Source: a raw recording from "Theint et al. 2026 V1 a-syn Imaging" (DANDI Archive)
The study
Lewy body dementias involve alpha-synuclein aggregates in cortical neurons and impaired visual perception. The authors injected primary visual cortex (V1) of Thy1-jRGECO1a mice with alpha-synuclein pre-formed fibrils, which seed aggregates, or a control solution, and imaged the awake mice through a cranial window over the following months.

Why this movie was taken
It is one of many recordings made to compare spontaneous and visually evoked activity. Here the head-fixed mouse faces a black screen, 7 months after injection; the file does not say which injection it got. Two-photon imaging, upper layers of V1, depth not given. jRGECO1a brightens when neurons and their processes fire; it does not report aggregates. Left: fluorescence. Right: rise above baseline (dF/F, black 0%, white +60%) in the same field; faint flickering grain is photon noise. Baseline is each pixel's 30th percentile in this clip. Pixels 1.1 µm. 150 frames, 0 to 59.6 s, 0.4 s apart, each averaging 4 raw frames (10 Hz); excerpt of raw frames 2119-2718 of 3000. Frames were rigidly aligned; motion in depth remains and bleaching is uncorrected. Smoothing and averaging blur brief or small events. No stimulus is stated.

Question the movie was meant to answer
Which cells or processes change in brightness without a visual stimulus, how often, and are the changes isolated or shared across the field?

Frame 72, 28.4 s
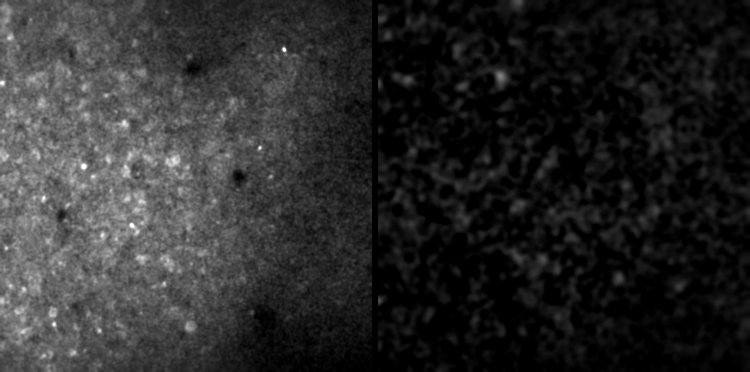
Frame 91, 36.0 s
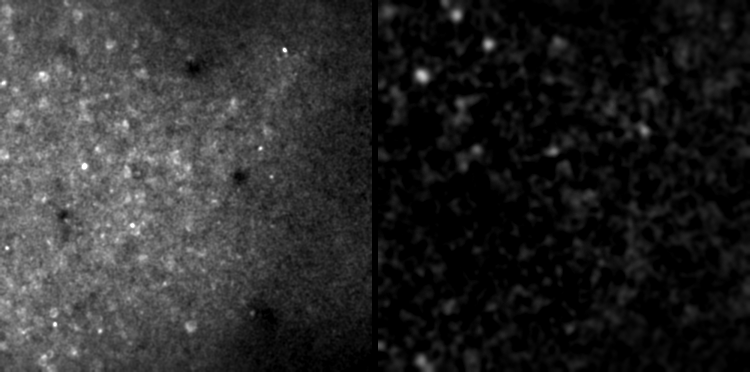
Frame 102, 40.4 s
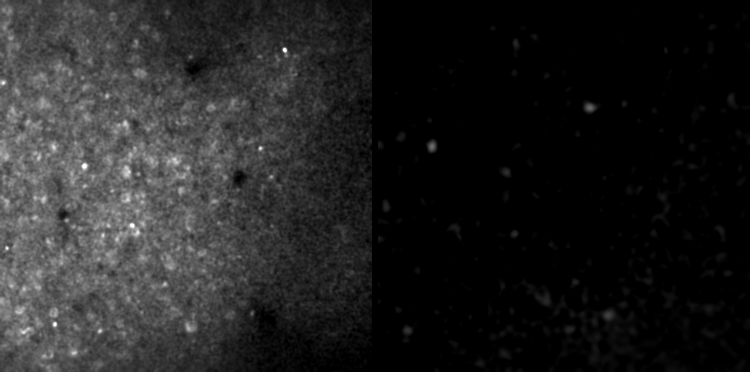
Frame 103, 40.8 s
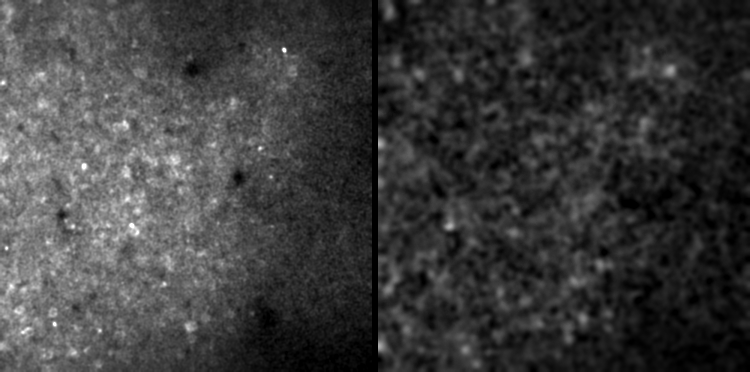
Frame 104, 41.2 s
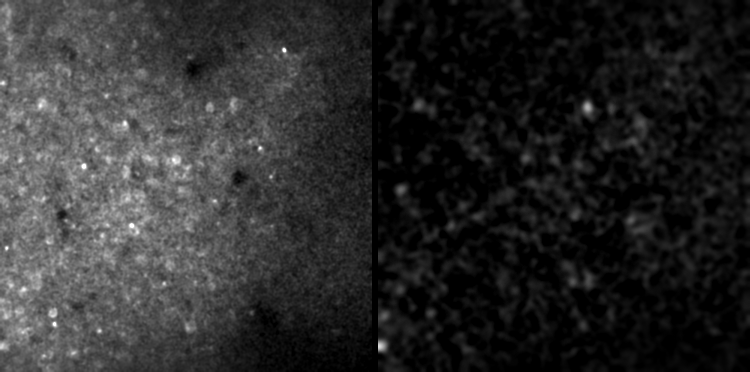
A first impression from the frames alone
Two separated sites repeatedly rise together across half the movie. In the sampled frames both are raised at 22.0, 32.0, 37.2 (weakly), 38.8, 51.6 and 52.4 s, and at 32.0 s they are the two strongest rises in the close-up. The pairing is not obligatory: at 20.4, 20.8 and 23.6 s the central site is raised without its partner, and at 45.6 s the vessel-side site rises without the central one. This argues against light spill-over between them. Inference: common input, or direct or indirect coupling between two neurons. Different branches of one neuron are possible but fit the independent events less well. The contact sheets are selected frames, so the coincidence rate is only a lead.

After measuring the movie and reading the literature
Two separated brain cells repeatedly brighten together
In one minute of recording from a mouse facing a black screen, two spots in the visual cortex that look like nerve cells about 0.08 mm apart brightened together in five episodes, far more than chance predicts, although one of them also brightened alone: an ordinary sign of cells that share activity.

The decisive tests of cause could not be run: the clip holds 60 s of a 300 s recording, at 0.4 s per frame, in one plane, without running or pupil records. What follows concerns one pair of sites in one movie.

Two compact spots about 82 µm apart brighten together without any stated stimulus. Both are roughly cell-body sized and keep a similar outline across the strong events; that they are two neurons is an inference.

The first reader's frames hold up, though 37.2 s is weak. All 5 episodes of the vessel-side site, and 5 of 6 of the central one, overlap. Their traces correlate at 0.73, the strongest of 4,913 pairs; none of 200 randomly shifted fields matched it. It also ranks first among 44 pairs of similar activity and spacing.

The central site is also bright while its partner is low, at 20.4-21.2 and 22.8-23.6 s. The supposed solo event of the vessel-side site at 45.6 s is instead the tail of a joint event in which the central site decays sooner. The central-only stretches make branches of one cell unlikely, not impossible. Quiet tissue between the sites argues against spill-over.

Could processing have made this? Rigid alignment and a single plane leave depth motion, and the surrounding rings do co-vary (about 0.8), but removing motion, focus and brightness measures leaves 0.72. Averaging four raw frames blurs events and hides short lags. Clipping flattens peaks, without creating coincidence. The excerpt matters most: correlation rises from 0.30 in the first 20 s to 0.88 in the last, so the rate over the full recording is unknown.

Evidence also runs against a special pair. Other sites follow more loosely. Once components shared with the field are removed, the pair remains first but barely ahead of the next (0.50 against 0.49 with ten removed), and it ranks fourth for frame-to-frame changes. Shared activity in a small group fits best; common input, state and coupling are not separable.

The same test finds comparable pairs in four of five other movies and none in the fifth. Persistence of these cells could not be tested.

Co-active ensembles during spontaneous activity in awake mouse visual cortex are established (PMC8376248). Pairwise correlations in an alpha-synuclein model were unchanged when mice were stationary (PMC8643497). The source preprint could not be read and the injection is unknown, so no link to pathology follows. The finding is genuine but ordinary.

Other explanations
1. Branches or compartments of one neuron (about 10%). For: highest r in the field, near-zero lag, 5 of 5 A episodes accompanied by B. Against: B-alone stretches, different decays, soma-sized sites, no linking process in the seed maps. Compartment-specific signals or a process out of plane cannot be excluded without a stack.
2. Motion, focus or brightness artefact (about 4%). For: A lies beside a vessel; local rings correlate at 0.78-0.84; A correlates 0.41 with focus, B -0.46 with image similarity. Against: residual shifts at most 0.35 px; partial r with all these nuisances is 0.72; static puncta and vessels correlate -0.31 to 0.29; all radii and rings give 0.67-0.74 after subtraction or regression.
3. Light spill-over or shared neuropil (about 1%). Against: 82 µm separation, midpoint r about 0, dissociations.
4. Chance overlap of slow transients (about 5%). For: few episodes, both sites quiet early. Against: shift tests.

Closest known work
Nearest, PMC8376248 (opened at matched passages; Long-term stability of cortical ensembles, eLife 2021): awake mouse visual cortex L2/3, spontaneous activity with a static blue screen; significant pairwise co-activity defines ensembles. Same: co-active cells without a changing stimulus. Differs: GCaMP6, multiplane, tracked over weeks, ensembles rather than one pair. Left as new: only this individual pair, not the phenomenon.
PMC8643497 (opened at matched passages; Brain Commun 2021): striatal alpha-synuclein fibrils, awake S1; pairwise correlations compared with circularly shifted data; no group difference when stationary, raised during whisking. Differs: area, indicator, group averages; injection here unknown.
PMC6974354 (not opened, search abstract): widespread correlated transients throughout L5 apical tufts in V1, relevant to the one-neuron rival.
PMC6181368 (not opened): Thy1-jRGECO1a mice, the indicator.

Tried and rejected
Motion, focus and global-brightness regression: pair survives. ROI radii, rings and neuropil regression: survives. Dropping any one of five main episodes: r 0.69-0.80. A fixed lead of one cell: not found, but at 0.4 s only. A connecting process: none in the seed maps, one plane only. Lasting pair: vessels match the 2-month movie but cells do not; mapped r = -0.07 at near-silent positions, uninformative. An exclusive pair: rejected. The reader's 45.6 s A-only event: rejected. Display clipping: up to 29% of A's and 55% of B's pixels in a bright frame, so peak sizes are underestimates.

